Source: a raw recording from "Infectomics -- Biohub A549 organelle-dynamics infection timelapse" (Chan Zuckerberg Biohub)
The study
Live A549 human lung adenocarcinoma cells carrying a fluorescent organelle reporter were imaged in 3D over time on Mantis, a combined label-free and light-sheet microscope, to follow organelles with and without virus infection. With this marker, uninfected control and dengue virus (MOI 5) wells were filmed, 8 fields each.

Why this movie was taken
It is one uninfected control field, from well B1, with no virus or vehicle added; it was not chosen for what it shows and may be uneventful. Top panel: green is SEC61B (endoplasmic reticulum). A viral sensor (magenta) is listed, but this well shows only background there, so its cells appear to lack it. Bottom panel: label-free phase of the same field, one plane. 125 frames, 10 min apart, from 4 h to 24.67 h after the other wells were infected (taking the archive's time as the first frame). 0.189 µm per pixel. Fluorescence is a projection that may not span the cells' whole depth, shown at fixed contrast with gamma 0.7; the brightest parts can saturate. Bleaching, drift and focus are uncorrected. Other fields of this well may overlap this one.

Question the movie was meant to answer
Without infection, how do the endoplasmic reticulum signal and the cells' shape, position and number behave over about 20 h, as a baseline for the infected wells?

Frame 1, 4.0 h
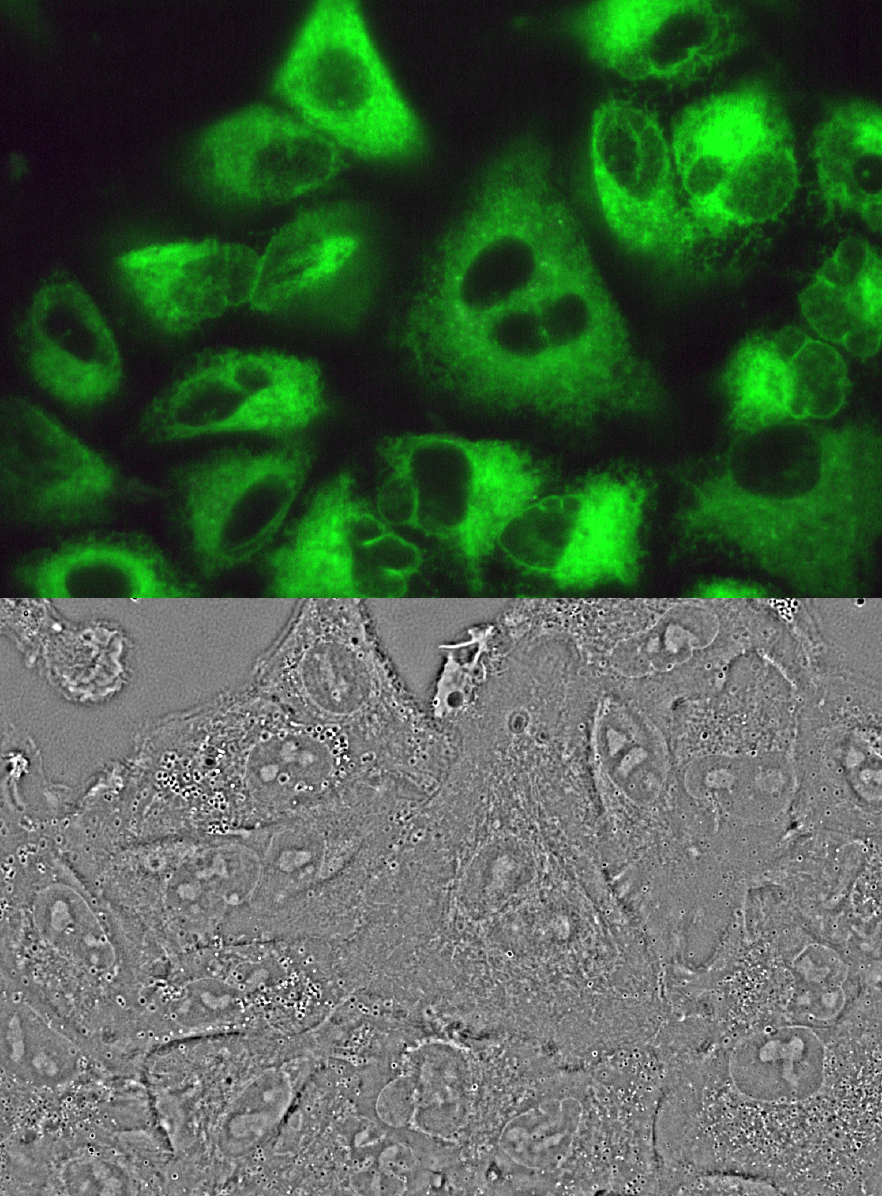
These are A549 lung carcinoma cells whose endoplasmic reticulum (ER) is marked by SEC61B, a membrane-anchored subunit of the channel that feeds new proteins into the ER. The ER is one continuous membrane: the nuclear envelope joins stacked sheets near the nucleus and a tubule network that motors and microtubules keep remodelling toward the cell edge. Dengue virus is known to build its replication sites from this membrane, so these uninfected cells will show how much ER change and cell movement, division or loss occurs without virus.

At the start the cells form a nearly continuous, flattened layer bordering open substrate. Their ER looks intact, with thin envelope rims, dense reporter often massed on one side of the nucleus, and lacy tubules at the margins; thin lamellae barely register although phase shows them spreading further. Signal differs greatly between cells, probably through both reporter level and thickness. Nucleoli are distinct, and no cell is clearly in mitosis. Several nuclei are lobed, folded or multiple: the large central cell has three nuclear profiles, possibly from failed division or one lobed nucleus, so abnormal nuclei belong to the baseline. Some cells hold clustered refractile granules, perhaps lipid droplets or lamellar bodies. One rough, rounded cell at the open edge, with almost no reporter, may be dying or poorly attached.

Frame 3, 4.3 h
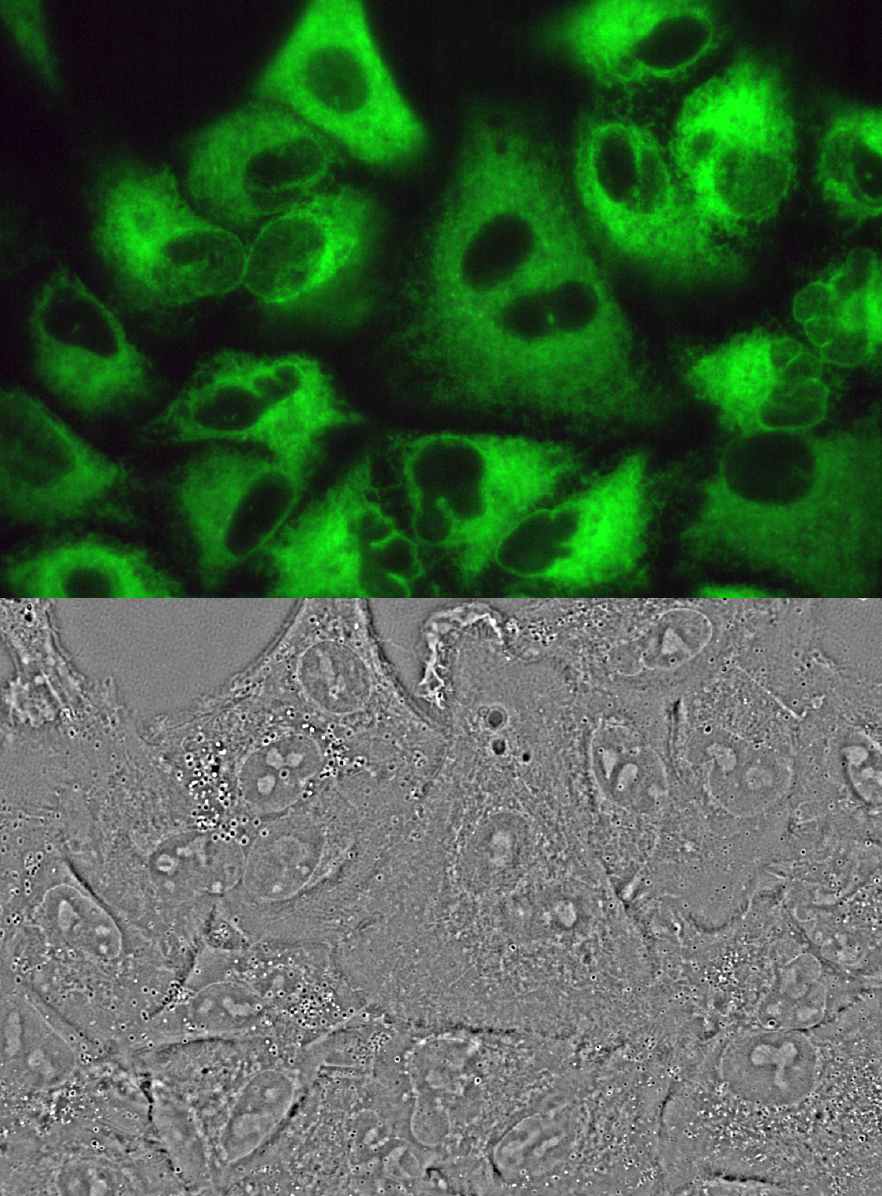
The cells are already crawling and reshaping within 20 minutes, and their ER moves with them. At the open edge the left-hand cells push thin lamellae over substrate that was bare, and lively ruffles, probably actin-driven, fold and unfold there. Behind the ruffle next to the large central cell, phase shows round vacuoles, perhaps macropinosomes. The rough, rounded body I suspected of dying has become a ruffled margin joined to the layer, with faint SEC61B signal now entering that corner, so a motile cell is more likely.

In the touching pair on the left, the reporter-rich ER spreads out around rounder nuclear outlines. Several nuclear divisions also look less complete: the lower-centre cell's membrane partition now ends partway across, and the central cell's two lower profiles nearly merge. This favours lobed nuclei with deep envelope folds, although a small focus shift could contribute. No cell divides or is clearly lost.

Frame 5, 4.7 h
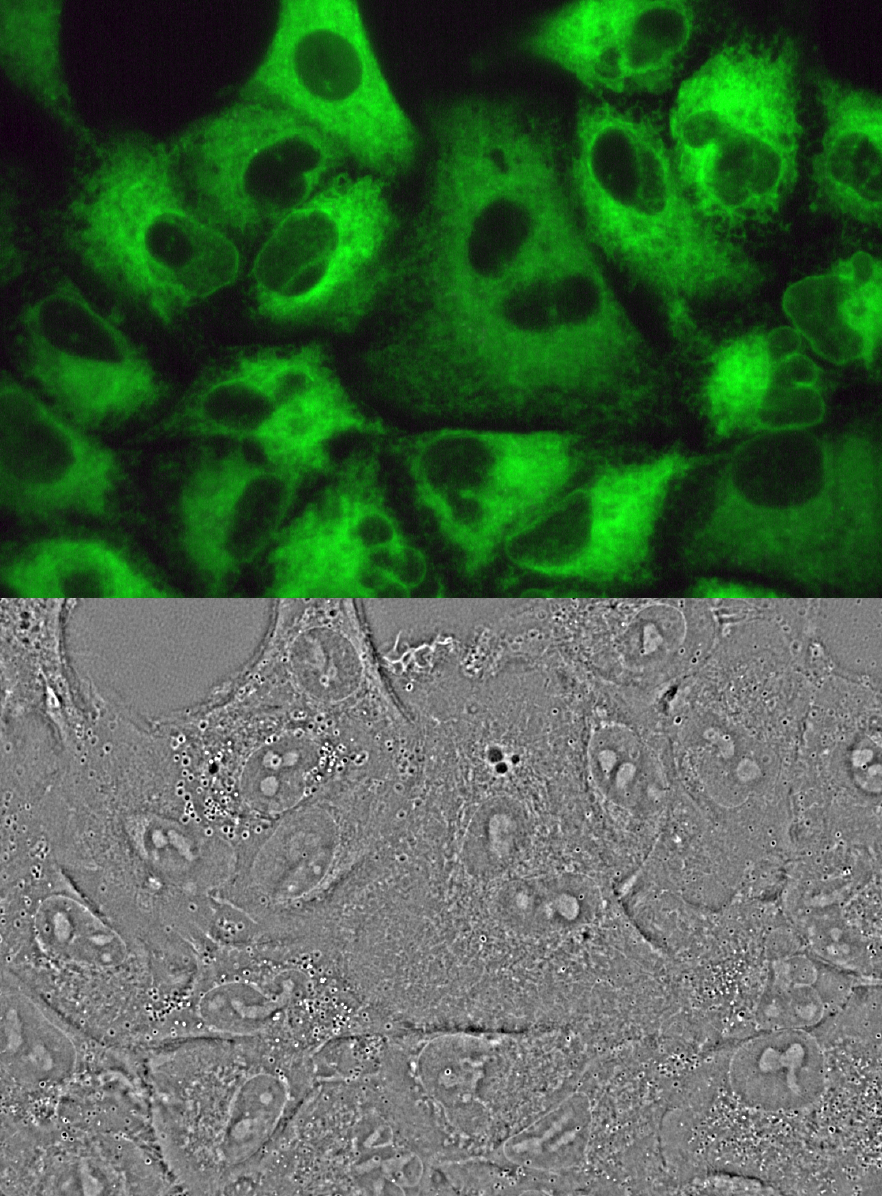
The cells keep crawling and take in fluid at the open edge. The large central cell's ruffle collapses from a tall fold into a flatter fringe lying closer to its triangular neighbour, as actin-driven ruffles typically do while they test free substrate. Behind it, the round vacuoles gather into a tight cluster nearer the nucleus and turn uniformly dark in phase, and SEC61B signal has a hole at the same spot. The vacuoles therefore push the ER aside and probably hold dilute fluid, which fits macropinosomes carried inward from the ruffle, though their uptake was not seen.

The touching pair on the left draws apart at the nuclei, and each cell's ER fans out into a lacy edge. ER reaches further outward in many cells at once, so a slightly lower focal plane probably adds to this spreading. The central cell's two lower nuclear profiles stay joined, consistent with one lobed nucleus. No cell divides or dies.

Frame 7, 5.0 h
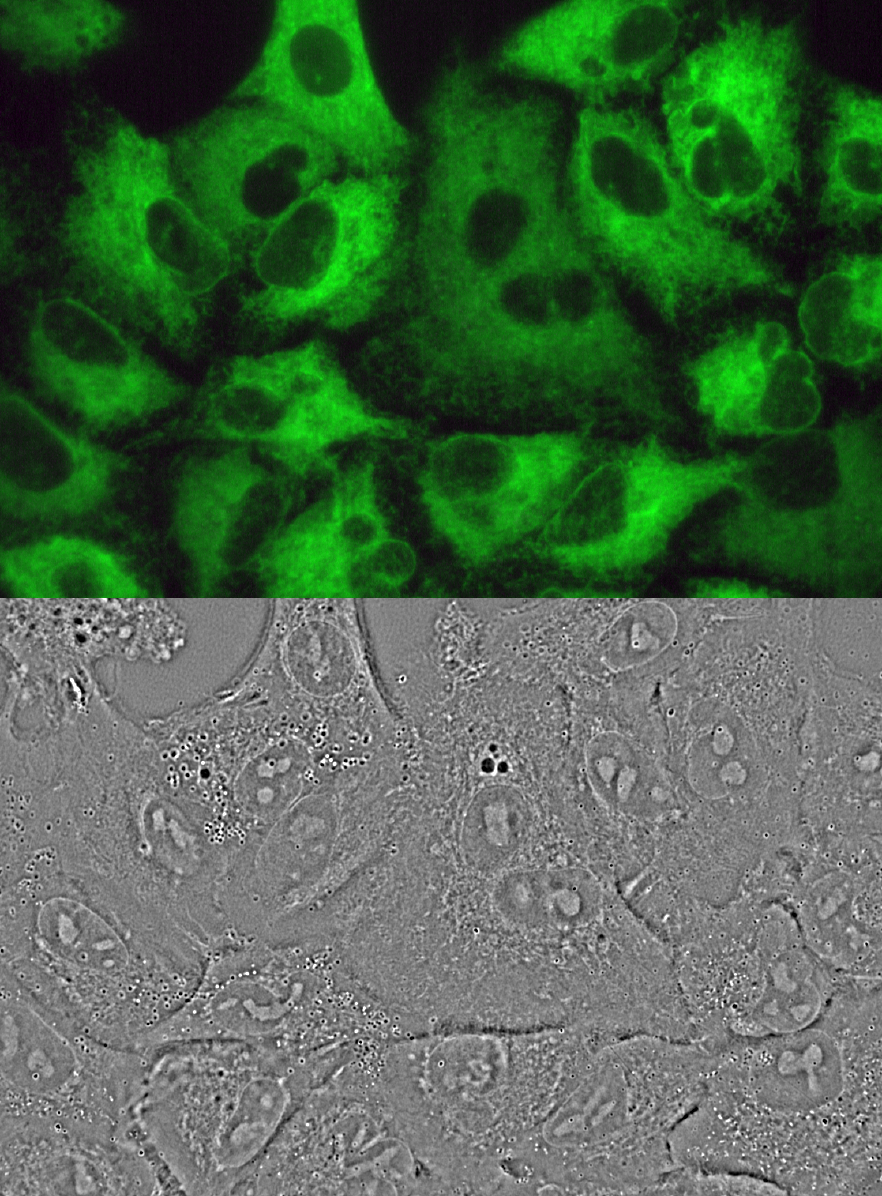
The cells keep remodelling their margins, and the vacuole-forming behaviour now appears in a second cell. At the far left of the open edge, a ragged, granular margin bulges over bare substrate while the same cell's thin ER-bearing tail pulls back. SEC61B signal gathers into that margin but leaves round gaps where phase shows dark vacuoles, probably also macropinosomes. The central cell's ruffle folds into a narrow, upright crest, and its ER extends further toward the edge behind it.

The central cell's vacuoles persist in phase, slightly smaller, yet their gap in SEC61B signal nearly closes. ER may be lying above or below them, or the sampled depth may have shifted, so displacement there is less clear than I wrote earlier.

The neighbour to its right draws out a slender ER strand at 4.8 h, then loses it as its ER front broadens. Internal nuclear divisions come and go, still favouring folded envelopes; no cell divides or dies.

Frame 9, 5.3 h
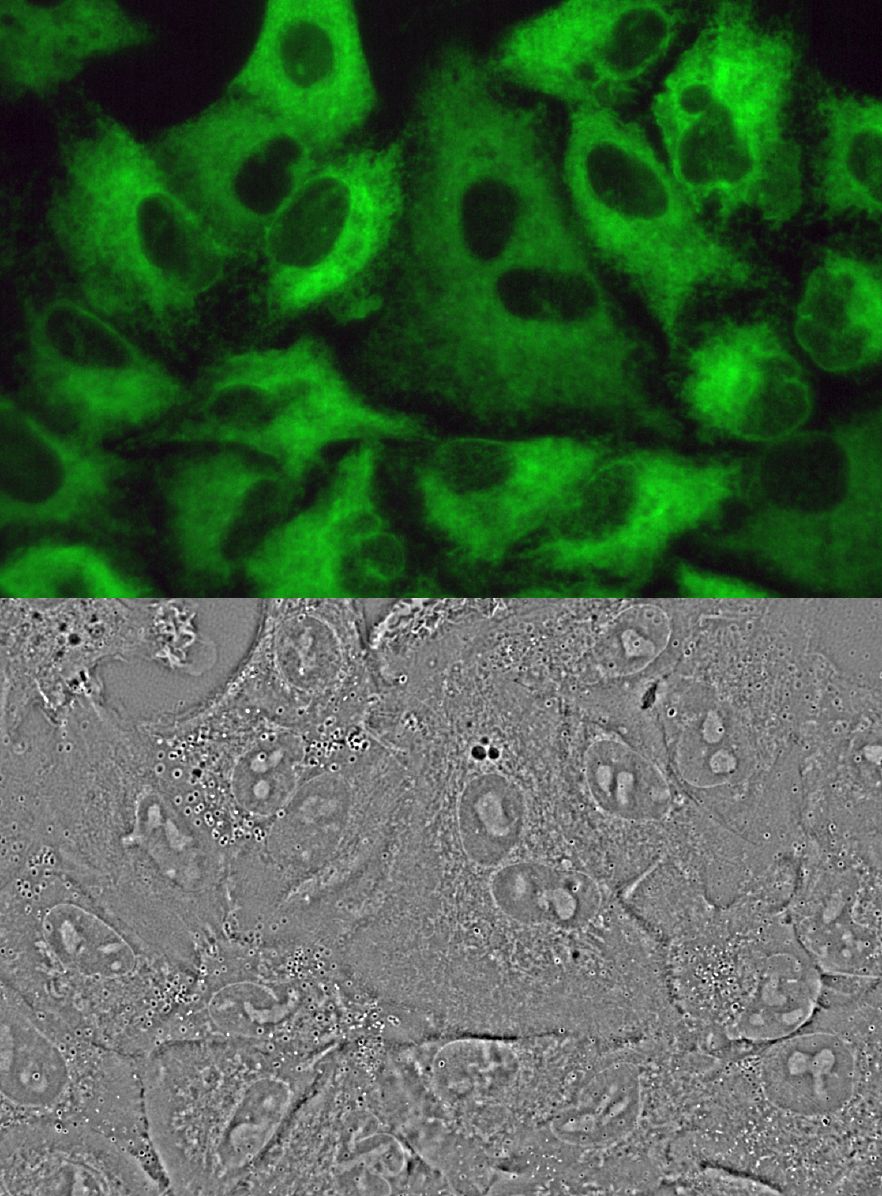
The large central cell's leading edge advances into the free space beside its triangular neighbour. Its narrow crest widens into a tall fold and then a broad ruffle, while a thin lamella, probably driven by actin assembly, covers the bare strip that had separated the two. The triangular cell's ER corner on that side pulls in. At the far left, the vacuole-bearing cell ruffles again and sends a smooth, thin lamella over substrate; SEC61B signal follows only partway, consistent with the ER lagging behind the actin edge.

The central cell's three vacuoles now look like two. Fusion, shrinkage or one leaving the focal plane could explain this. Their ER gap reappears at 5.2 h and then fades, so it depends partly on sampled depth.

The lower central nucleus shows one oval outline in phase, and its partition has shrunk to a short inward spur, strengthening the case for a folded envelope. The cell therefore probably has two nuclei, one of them notched. The brighter cell of the left pair extends a small ER-filled protrusion. No cell divides or dies.

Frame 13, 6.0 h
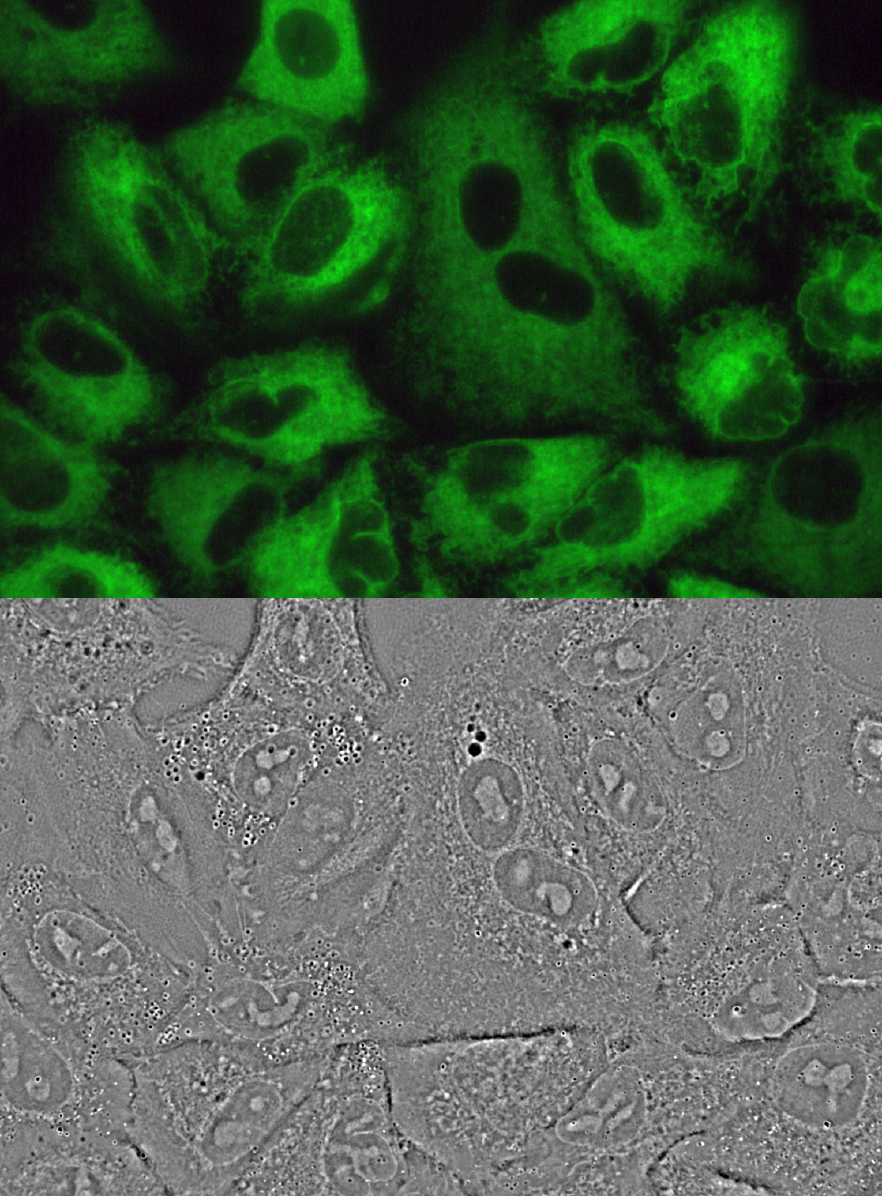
The far-left cell keeps spreading while the central cell's protrusion proves short-lived. The far-left, vacuole-bearing cell advances steadily along the open edge: its nucleus comes into view, its ER reaches further over the substrate, and its pointed lamella extends to the triangular cell, shrinking the open area to a small pocket. Actin-driven edge growth probably leads, with ER and nucleus following. The central cell's tall ruffle beside the triangular cell is gone and smooth, bare-looking substrate is back there, so that advance was apparently a transient probe. The granule-rich cell below the left pair pulls in its ER-filled tail on the central cell's side.

The brighter left-pair cell's protrusion now appears as an ER patch beyond a dark strip, beside a fold in phase. It is probably still joined by thin or out-of-plane tubules. The central cell again shows at least three vacuoles, now stacked, which argues against the fusion I suggested; its two nuclei have smooth outlines.

In the lower-centre cell, a second, smaller ER-free compartment persists beneath the nucleus, perhaps a nuclear lobe, micronucleus or vacuole. This cell turns coarsely granular in phase and its nucleoli become hard to find. Surface ruffling, thickening or early mitosis could each explain that, but its nuclear outline remains. No division or death is visible.

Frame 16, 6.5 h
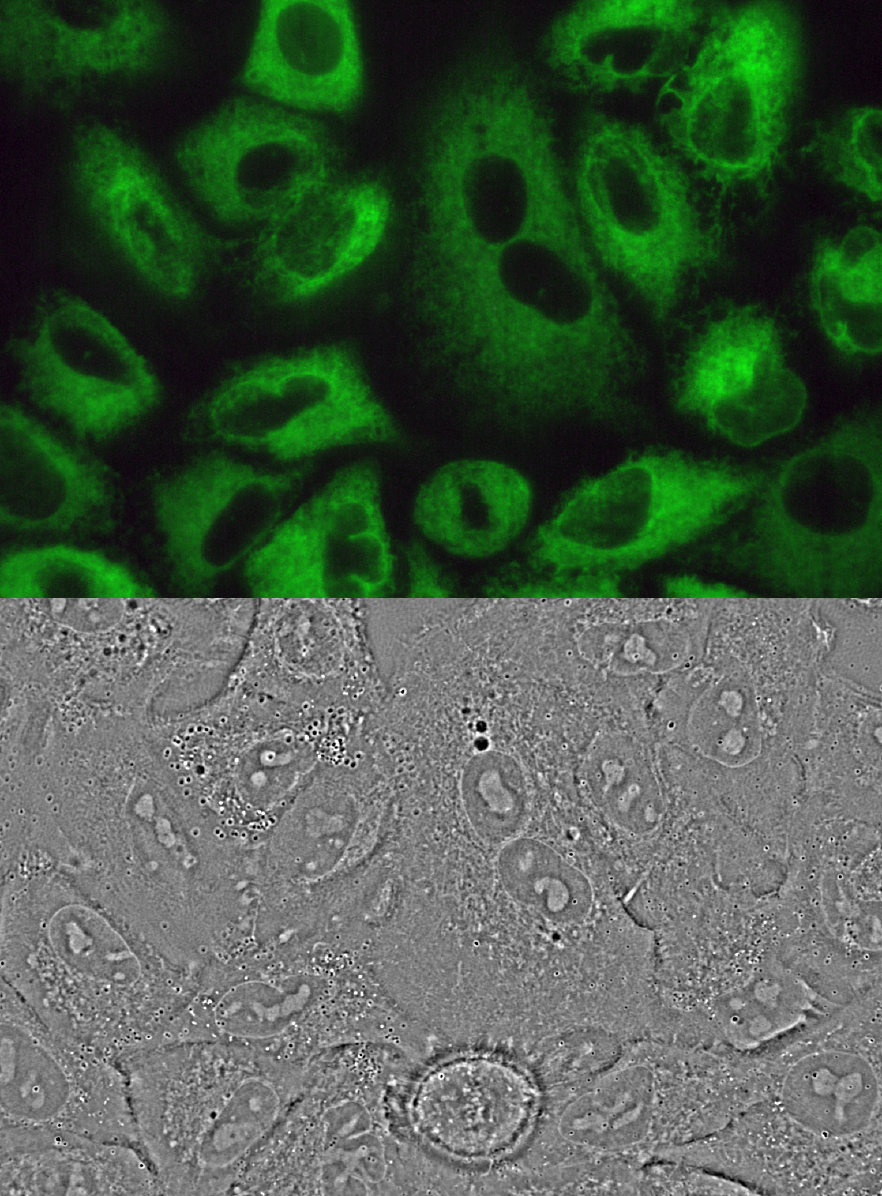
The lower-centre cell enters mitosis, which settles its ambiguous granularity at 6.0 h as a prelude to division. Its nuclear outline is lost by 6.3 h as it shrinks inward, and by 6.5 h it is round, with fine spikes around it, probably retraction fibres still holding it to the substrate. Its ER stays intact but now fills the rounded body, leaving one narrow central gap where chromosomes have probably lined up as a metaphase plate, since they and the spindle exclude ER. Breakdown falls between 6.0 and 6.3 h; defocused ER signal at 6.2 h prevents closer timing.

The smaller ER-free compartment is no longer separate, so a nuclear lobe or micronucleus now seems likelier than a vacuole. The plate lies across the cell's former long axis, so the spindle probably follows that axis, as is common in cultured cells. Chromosomes have not visibly separated.

Elsewhere, the left-pair cell's detached-looking ER patch is gone, probably withdrawn or out of plane. Other cells keep their interphase ER, and none is lost.

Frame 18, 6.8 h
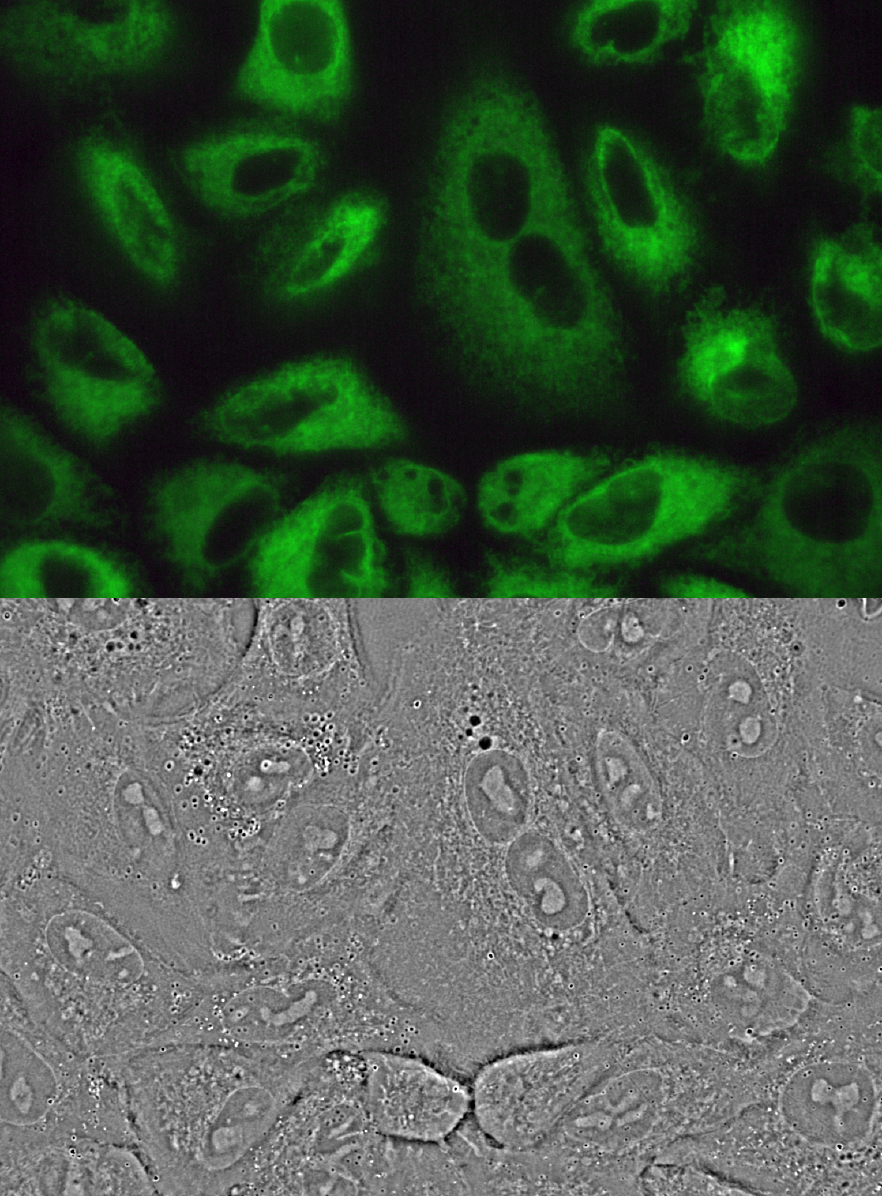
The lower-centre cell completes chromosome segregation and nearly completes cytokinesis, giving two daughters within 20 minutes. By 6.7 h its ER has split into two separate masses, and both daughters have rough, knobbly surfaces, probably cortical blebs that relieve pressure as the furrow closes. By 6.8 h they are smoother and spreading away from each other, still touching at a narrow neck, probably a midbody bridge. They separate across the former plate, supporting the spindle axis I inferred.

Each daughter inherits substantial ER, so the organelle is partitioned rather than rebuilt. Several small ER-free compartments now lie in each daughter. They are probably reforming nuclei whose chromosomes are being wrapped by ER-derived envelope in lobes, but micronuclei or vacuoles are possible; if they persist, they could help explain this population's irregular nuclei.

Elsewhere, the outer lacy ER fades in several cells at once, so a higher sampled plane is likelier than retraction. No cell is lost.

